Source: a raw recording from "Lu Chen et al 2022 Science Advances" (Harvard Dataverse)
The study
Six head-fixed mice were filmed with a miniscope and a behaviour camera during air, heat or von Frey filament stimuli to the face, with whiskers intact or removed. Other mice had fibre photometry. The authors' code scores stimuli, whisking and wiping.

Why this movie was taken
It is one session of that collection: awake C57 mouse c2h1 on a wheel, whiskers intact, with noxious hand-held 0.4 g von Frey pokes (under 1 s) to the whisker pad every 20-30 s. Exact stimulus times were not deposited; the tool or a fingertip may enter the camera view. One-photon imaging shows synapsin-GCaMP6f (brighter with more calcium) in layer 2/3 of barrel cortex, around the C2 barrel. Large left panel: smoothed local dF/F, broad background changes subtracted; black is each pixel's 30th percentile, white +11.2%. Vessel outlines there can come from motion or blood volume. Top right: raw fluorescence, half size. Bottom right: the mouse; whisk cycles are not resolved. The excerpt has 160 frames of 0.2 s (each a mean of 4), covering 117.0-149.0 s of 35 min. Brain panels are rigidly motion-corrected. Camera sync is approximate, so sub-second lags are unreliable. Pixel size is unknown. The excerpt was not chosen for its content and may be uneventful.

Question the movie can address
Does calcium activity in this field change over the excerpt, where, and does any change accompany visible stimuli or movements of the mouse?

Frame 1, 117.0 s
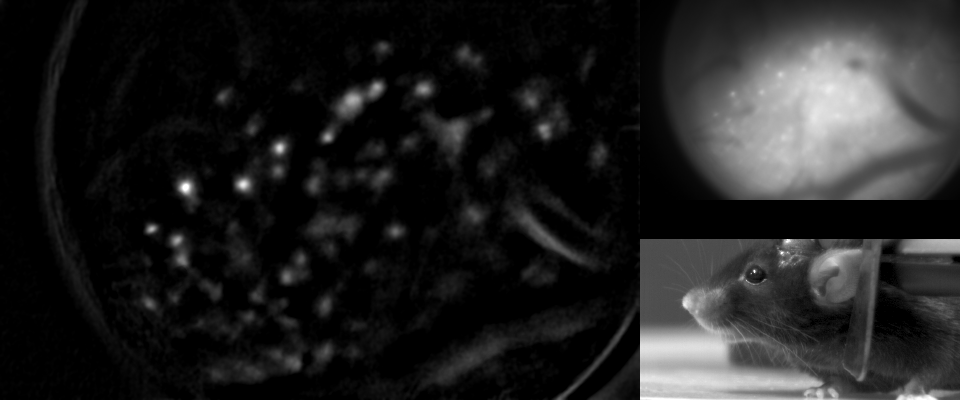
Layer 2/3 neurons of barrel cortex carry GCaMP6f under the synapsin promoter, so spiking that lets calcium into a cell body makes it fluoresce more, with a rise over tens to hundreds of milliseconds and a slower decay. Synapsin drives expression in neurons generally, so excitatory cells and interneurons cannot be told apart here. From other work, touch and noxious signals from the whisker pad travel through trigeminal afferents and brainstem to the thalamus, then to layer 4 and up into layer 2/3, where excitatory cells fire sparsely under strong inhibition. The pokes test whether brief noxious contact recruits these cells, beyond activity linked to whisking or arousal.

At this moment the network is sparsely active. A few compact, soma-sized spots stand well above their own baselines, several dimmer ones are scattered between them, and most of the field sits near baseline. Broader hazy patches are probably out-of-focus cells or neuropil; the bands along the large vessels probably reflect motion or blood volume. The mouse stands with its eye open, whiskers spread and forepaws down, and no filament or fingertip touches its face. This activity is therefore probably ongoing, although one frame cannot exclude decay from an earlier poke or whisking.

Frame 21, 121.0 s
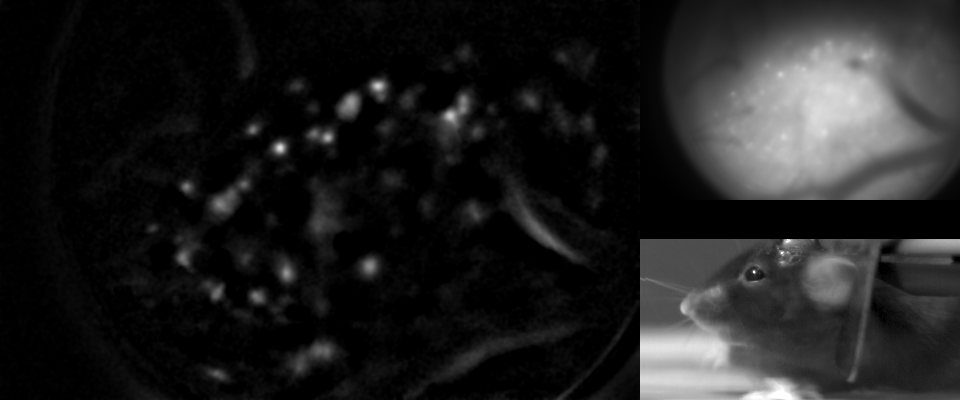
Before the filament appears, individual layer 2/3 neurons take turns being active, which supports the earlier reading of ongoing firing. A cell beside the right-hand vessel brightens by 117.6 s, then fades over several seconds, probably a spike burst followed by slow calcium clearance and indicator decay. The brightest cell on the left also declines, while a close pair in the upper field rises by 120.4 s.

The filament comes into view at 119.8 s and touches the snout by about 120.2 s. The mouse holds still until 120.8 s; by 121.0 s it is reacting, its ear and forelimbs blurred with movement while the head stays fixed. One left neuron and one lower-left neuron climb steadily through this period, but from about 119.8-120.0 s, when the filament was approaching rather than clearly pressing. Many other cells dim, and raw fluorescence of the field as a whole has not yet risen. The two climbing neurons may be responding to whisker or skin contact as the tool arrives, but ongoing firing is an equal possibility, because other cells rose without any tool.

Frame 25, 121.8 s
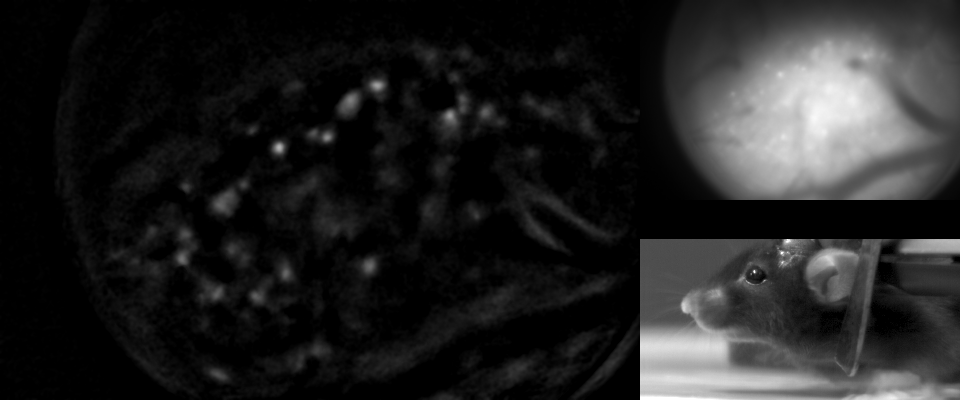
Fluorescence rises across the whole cortical field as the mouse breaks into movement. Raw fluorescence climbs by about 10% between 121.0 and 121.8 s, in nearly all of the tissue. In other work, layer 2/3 of barrel cortex becomes more active with running [PMC6565743], so calcium in neuropil and out-of-focus cells probably contributes. Calcium-insensitive GFP also brightens slightly at running onset elsewhere in cortex [PMC12119086], so blood and motion effects may contribute too.

The filament still touches the snout at 121.2 s and is gone by 121.4 s. The ear then stops blurring, while the forepaws and trunk keep moving, so the mouse is probably stepping on the wheel. Rise, poke and movement overlap too closely to separate.

In the local map, which subtracts broad background, most active neurons appear to dim together, including the left and lower-left cells that had brightened around contact. Most of them do not dim in the raw image: their cell bodies brighten by a few per cent, less than the tissue around them. The shared dimming is therefore mainly a loss of contrast against a brighter surround, not firing that stopped together. A few upper-left neurons stay comparatively bright.

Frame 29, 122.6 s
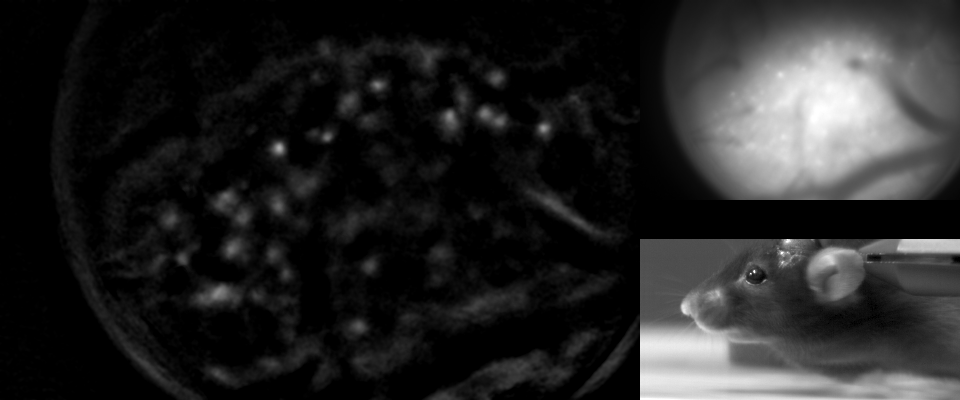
A different set of layer 2/3 neurons stands out as the mouse moves on the wheel, about a second after the poke, while the field-wide brightening reaches its peak, roughly 15% above its level at 121.0 s. Between 122.0 and 122.2 s, several left and lower-left cells brighten, with one near the lower centre. A pair on the upper right also strengthens, and a cell to its right climbs steadily through 122.6 s, as expected for calcium building up during continued firing. These cells brighten more than the tissue around them in the raw image too. Two cells in the upper chain keep fading.

No filament is at the snout. An upright plate beside the neck, there since the excerpt began, swings away at about 122.2 s. A forepaw then moves forward and the trunk blurs, probably stepping. From other work, direct touch responses begin within tens of milliseconds, so these later rises more likely reflect movement, whisking or arousal, though a delayed nociceptive effect remains possible. Vessel and field-edge bands change in the same step, so a focus shift may contribute, but it explains the steadily climbing cell less well.

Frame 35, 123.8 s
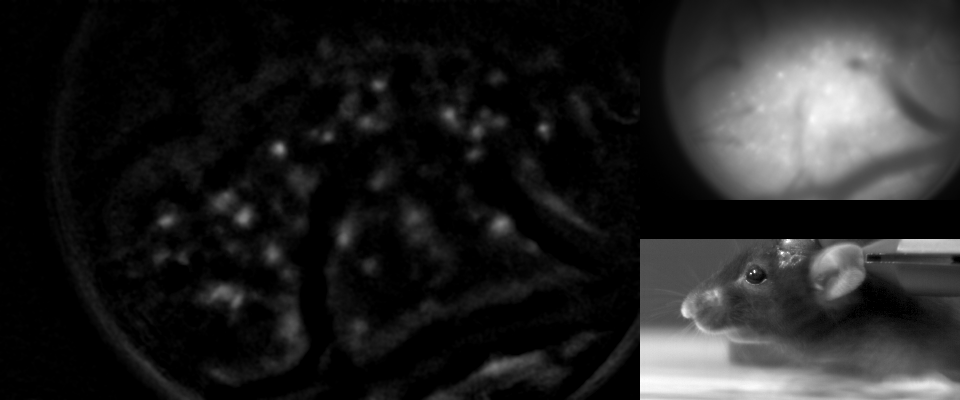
Activity keeps moving between layer 2/3 neurons as the mouse moves on the wheel, now toward the centre of the field. A compact spot beside the right-hand vessel climbs from about 123.0 s to 123.8 s, probably a neuron accumulating calcium through repeated firing. Part of the left cluster also brightens by 123.2 s, while the close upper-right pair and the cell beside it fade, as expected when firing slackens.

No tool touches the face. The trunk is briefly sharper at 122.8 s, then blurs again; by 123.6-123.8 s the ear turns and the back shifts behind it. Central activity was already rising before that ear movement, so movement, whisking or arousal may contribute, but no single trigger is clear.

The field-wide brightening is now subsiding, with raw fluorescence down by about 8% since 122.6 s. The vertical vessel loses slightly more than the tissue beside it, so it turns dark in the local map while its borders look brighter. More absorbing blood in a dilated vessel, known from other work during locomotion [PMC7556878], could cause this, as could a focus shift. The rise hugging that vessel is therefore less securely neural.

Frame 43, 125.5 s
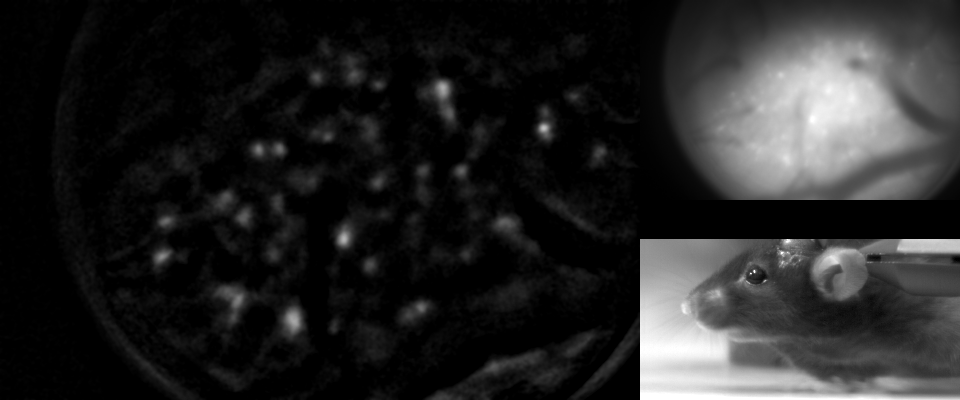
Layer 2/3 recruits several more neurons while the mouse keeps moving on the wheel with nothing touching its face. A pair at the far right brightens between 124.0 and 124.4 s and stays bright. An upper-central cell then climbs steadily, and another beside the lower vertical vessel rises sharply from 124.8 to 125.5 s, with smaller rises along the upper edge and far left. These staggered onsets fit separate firing bouts better than one synchronous sensory volley. Meanwhile the cell beside the right-hand vessel and its upper-right neighbours fade.

The vertical vessel's dark band narrows and its bright borders recede, so the earlier blood-volume or focus change may be partly reversing. The spot on its edge nevertheless grows brighter and more compact, making a neuron more likely there than the previous note allowed.

The trunk and forelimbs never stop, so movement or arousal may contribute. At 125.5 s a bright haze, perhaps a passing hand, fills the space ahead of the snout; no contact is visible, and most rises began earlier.

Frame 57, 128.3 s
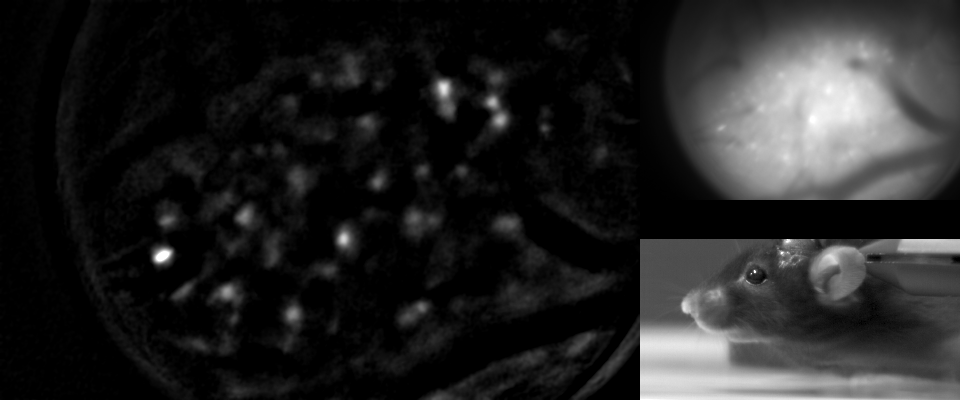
A single far-left layer 2/3 neuron now dominates the field. It has been climbing since about 125.3 s, is well above baseline by 125.9 s and stays near the top of the display range from about 126.5 s through 128.3 s. GCaMP6f would normally fade sooner after one brief burst, so this cell is probably firing repeatedly. Later, two or three upper-right and right-hand neurons strengthen, the first from about 126.9 s, while the far-right pair, the close pair left of centre and the cell left of the lower vertical vessel fade. The neuron at the vertical vessel's edge stays bright as the vessel's dark band largely disappears, further favouring a cell over a vessel artefact.

The haze before the snout is gone by 125.7 s, and a fainter one passes at 127.5 s, both without visible contact. The far-left rise began at or just before the first haze, too close to order, and one cell makes a weak case for a brushed whisker or arousal. The trunk and forelimbs keep moving, and the snout lifts at 126.9 s, perhaps in a sniff or whisk. The large lower vessel darkens meanwhile, so changing blood volume or focus may affect the hazier central rise.

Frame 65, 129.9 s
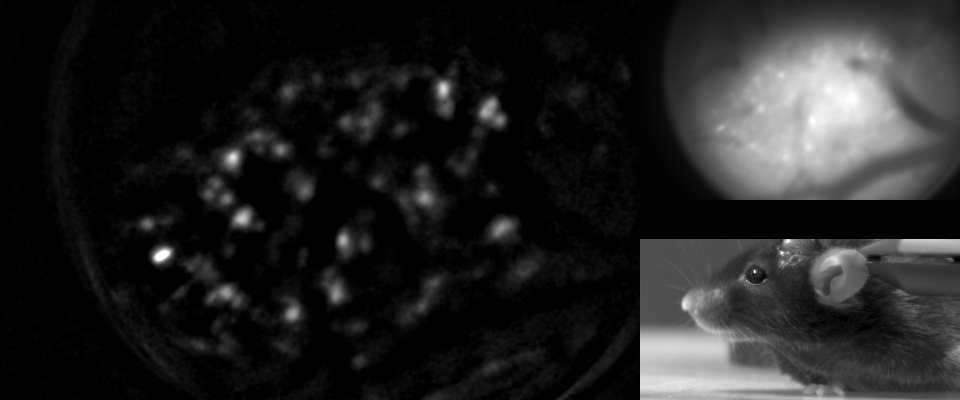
Layer 2/3 activity spreads into the left and upper-left field, and to one upper-right neuron, as the mouse comes to rest after about eight seconds of movement, with no tool at its face. One left neuron climbs from 128.5 to 129.3 s and then eases, as expected for a firing bout that slackens. The far-left neuron stays near the top of the range, so its firing is probably still being renewed, while the brightest upper-right cell weakens after about 129.1 s and another upper-right cell rises sharply from 129.5 s.

The mouse's trunk blur clears between 128.5 and 129.3 s, leaving sharp fur, planted forepaws and spread whiskers. The left cell's rise overlaps this settling, so stepping alone does not set which cells are active; whisking or lingering arousal could contribute.

By 129.7-129.9 s, a cluster of upper-left cells and one lower-central cell brighten almost together. Recruitment of neighbouring neurons is possible, but the bands along the large lower vessel recede at the same time and raw cell bodies look crisper. A focus shift as the body settled may therefore exaggerate this apparent synchrony.

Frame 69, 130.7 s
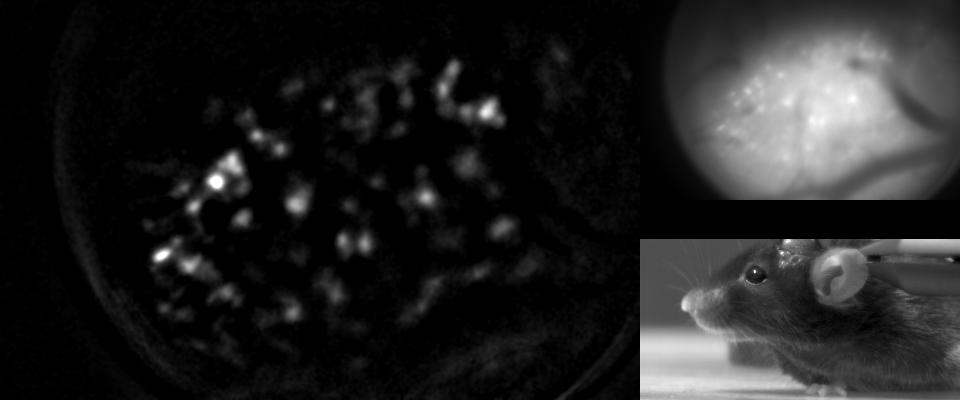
Layer 2/3 firing concentrates in the upper-left field while the mouse stands still, with no tool near its face. One neuron there climbs step by step from 129.9 s to the top of the display range by 130.7 s, as expected if repeated spikes add calcium faster than it is cleared. Cells touching it brighten later, along with a lower-left cell and a compact one left of centre, mostly from 130.5 s.

Neighbours do not follow one course: in the close pair near the centre, the right cell strengthens while the left one eases slightly, and the lower-central cells fade. Such divergence, and the unequal onsets, suggest that separate firing bouts contribute, so the focus shift raised earlier is unlikely to be the whole explanation. Raw cell bodies on the left do keep sharpening as the surrounding fluorescence dims, so focus may still enlarge the rises.

With no visible step or touch, ongoing local activity or small unresolved whisker movements are the likeliest drivers.

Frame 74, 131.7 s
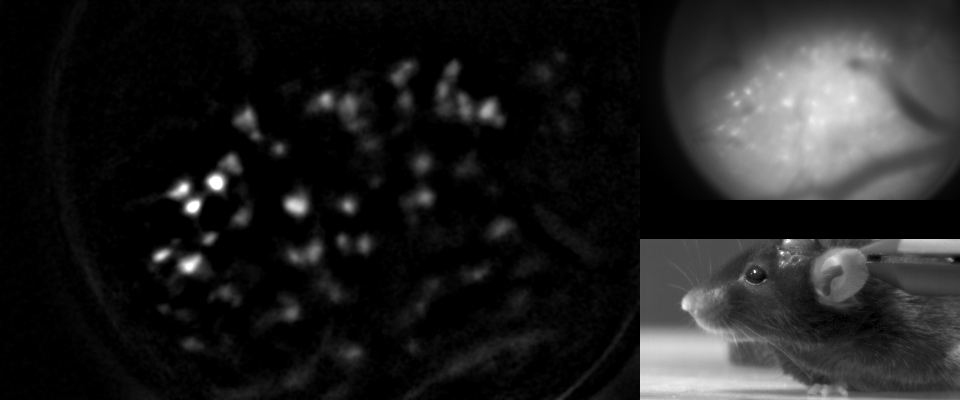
Layer 2/3 firing passes to further neurons within the left cluster while the mouse stands still and nothing touches its face. Next to the neuron that peaked earlier, which stays at the top of the range, one cell climbs to nearly the same level by about 131.3 s. A second, farther left, rises more slowly through 131.7 s. These staggered ramps suggest separate trains of spikes rather than one shared volley. Shared local input or recurrent excitation could link the neighbours, but this imaging cannot tell.

Other cells diverge: the left-of-centre neuron strengthens until about 131.3 s, then eases, while the close pair and several right-hand cells fade. In the lower-left group, the outermost cell dims as its neighbour brightens.

Left cell bodies remain crisp in the raw image and faint vessel outlines shift, so a slow focus change may add to the rises. With posture steady, ongoing cortical activity or unresolved whisking remains likeliest.

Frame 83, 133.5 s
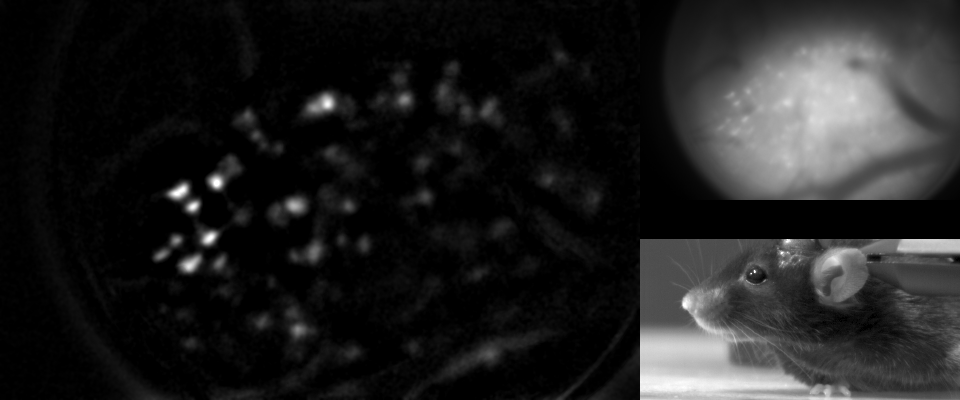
Layer 2/3 activity narrows to fewer neurons while the mouse stays planted with nothing touching its face. Most right-hand and upper-right cells dim gradually, as expected when firing slackens and calcium is cleared. Against that trend, one upper neuron climbs from about 132.3 s to a peak near 132.9-133.1 s and stays bright, and a cell between the upper and lower parts of the left cluster rises steadily until 133.5 s, probably from continued spiking.

Within that cluster, the neurons that led at 131.7 s ease by 133.5 s, including the outermost, as this riser draws level. The left-of-centre neuron also declines after about 132.9 s, as a dimmer spot appears beside it.

Opposite courses in adjacent cells favour separate firing bouts. The dimming also appears in the raw image, where most cell bodies lose more than the tissue around them, so it is not only an effect of background subtraction. Vessel outlines strengthen and several spots shrink, however, so slow focus or blood-volume drift may contribute. With no visible movement, ongoing cortical activity remains likeliest, though whisking is unresolved.

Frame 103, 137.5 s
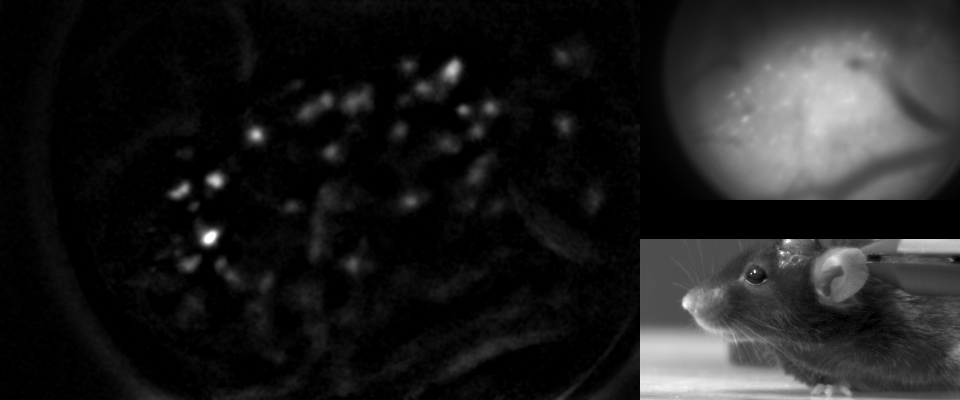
Layer 2/3 activity shifts from the left cluster toward the upper-right field while the mouse stands planted and untouched. Most left cells fade as their firing probably slackens, but the neuron between the cluster's upper and lower groups stays near the top of the range throughout. That is too long for calcium from one brief burst, so it probably keeps spiking.

In the upper right, neurons peak in turn: one near 134.9 s, its close neighbour near 136.1 s, and another above them by 137.5 s. A central cell rises and falls around 136 s. These separate courses suggest local firing bouts; a few cells cannot establish a travelling wave.

A more shared rise follows a brief snout and whisker movement at about 136.1-136.5 s. Raw fluorescence lifts by about 4% across the field by 137.1 s, an outer left neuron brightens again, and an upper-left cell flares at the end. Whisking or a passing rise in arousal could drive this, with no touch.

The vertical and right-hand vessels stand out as bright bands, the reverse of the vertical vessel's darkening during stepping. Reduced blood volume at rest could explain this, as could focus drift, which may also contribute to the cluster's dimming.

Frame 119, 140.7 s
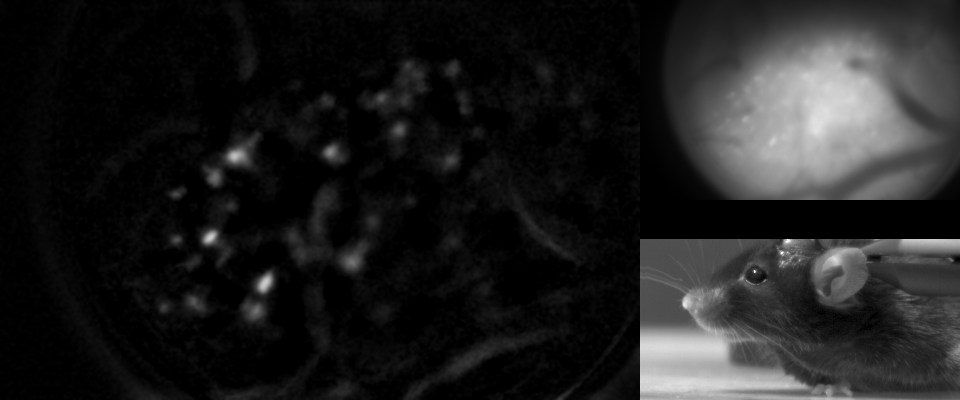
Layer 2/3 first becomes quieter, then recruits new neurons as the filament approaches for a second poke. The upper-left neuron that flared at 137.5 s fades over about two seconds, as expected after a brief burst, and most upper and right-hand cells also dim; this is the quietest stretch so far. Against that decline, a lower-left neuron climbs from about 138.7 to 139.9 s and stays bright, probably through repeated spiking. It rises while posture is steady, so it needs no visible trigger. The long-active left neuron weakens slightly by 140.7 s.

The snout and whiskers shift at about 139.9-140.3 s, the filament is in view by 140.3 s, and its tip is just reaching the snout at 140.7 s. Over the same half second a different upper-left neuron brightens sharply, as do several lower-left cells and a central patch, and raw fluorescence rises by about 6% across the field. Both rises begin before visible skin contact. Whisking, arousal as the tool nears or a touch to the whiskers could drive them, but sync is too coarse to order events so close together. The vessel bands narrow in the same step, so a small brain or focus shift may exaggerate the shared rise.

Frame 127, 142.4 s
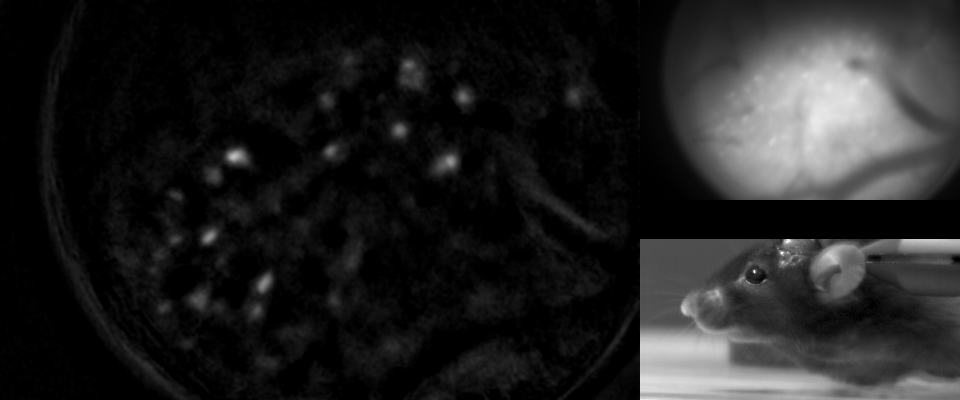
The mouse is poked and breaks into movement, while fluorescence rises across the layer 2/3 field and a few neurons rise more than the rest. The filament presses the snout from about 140.9 s and is gone by 142.0 s. The trunk softens by 141.2-141.4 s, then the ear turns and the forelimbs blur, as in an escape or startle-driven run. Raw fluorescence gains about another 8% by 142.4 s, much as it did with the first poke and run.

The upper-left neuron, already rising beforehand, peaks near 141.4 s and then fades. Several upper-right cells strengthen around contact, one next to them emerges by 141.8 s, and another keeps climbing to 142.4 s. Touch, nociceptive input, movement or arousal could each drive these rises. From other work, tactile input drives the barrel field better than noxious input does [PMC9243138], so a touch component is plausible.

In the local map the central patch, the lower-left cells and many others then fade. In the raw image most cell bodies do not dim; the tissue around them brightens more, so much of this fading is lost contrast. The field edge and right-hand vessel outlines shift with the running, so brain motion probably adds to it.

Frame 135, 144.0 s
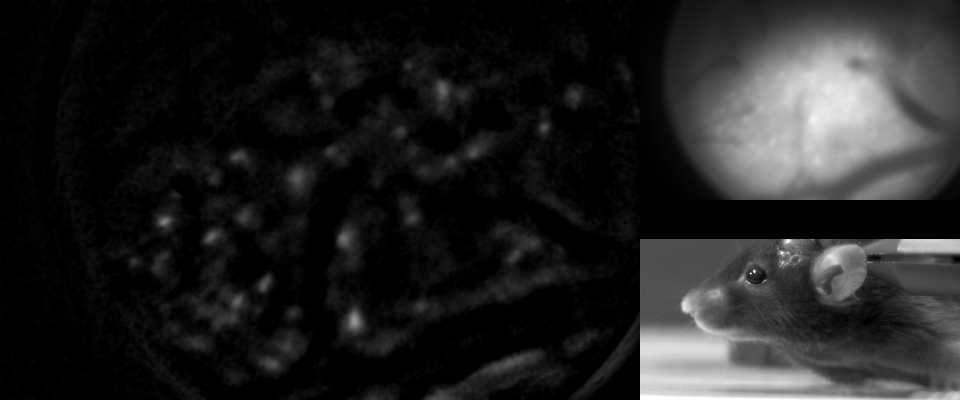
Layer 2/3 shifts to a different set of neurons as the mouse's run continues and then slackens. The upper-right and left cells that were bright at 142.4 s mostly fade by 143.4 s, now in the raw image too, as expected when firing slackens. Meanwhile a neuron beside the lower vertical vessel climbs steadily from about 142.6 to 144.0 s, and its cell body also brightens in the raw fluorescence, so a genuine spike train is likely. Another cell strengthens above it.

No tool touches the face. The trunk blurs until about 143.8 s; by 144.0 s fur behind the ear is sharp, though the forelimbs still blur. Far-left and upper-right cells emerge in that last half second, just as the field-edge and right-hand vessel bands drop away, so a brain or focus shift may contribute.

The vertical and large lower vessels darken progressively during the run, relative to the tissue beside them. This repeats the vertical vessel's darkening during earlier stepping and strengthens the case for movement-linked dilation, though focus drift could also recur with movement.

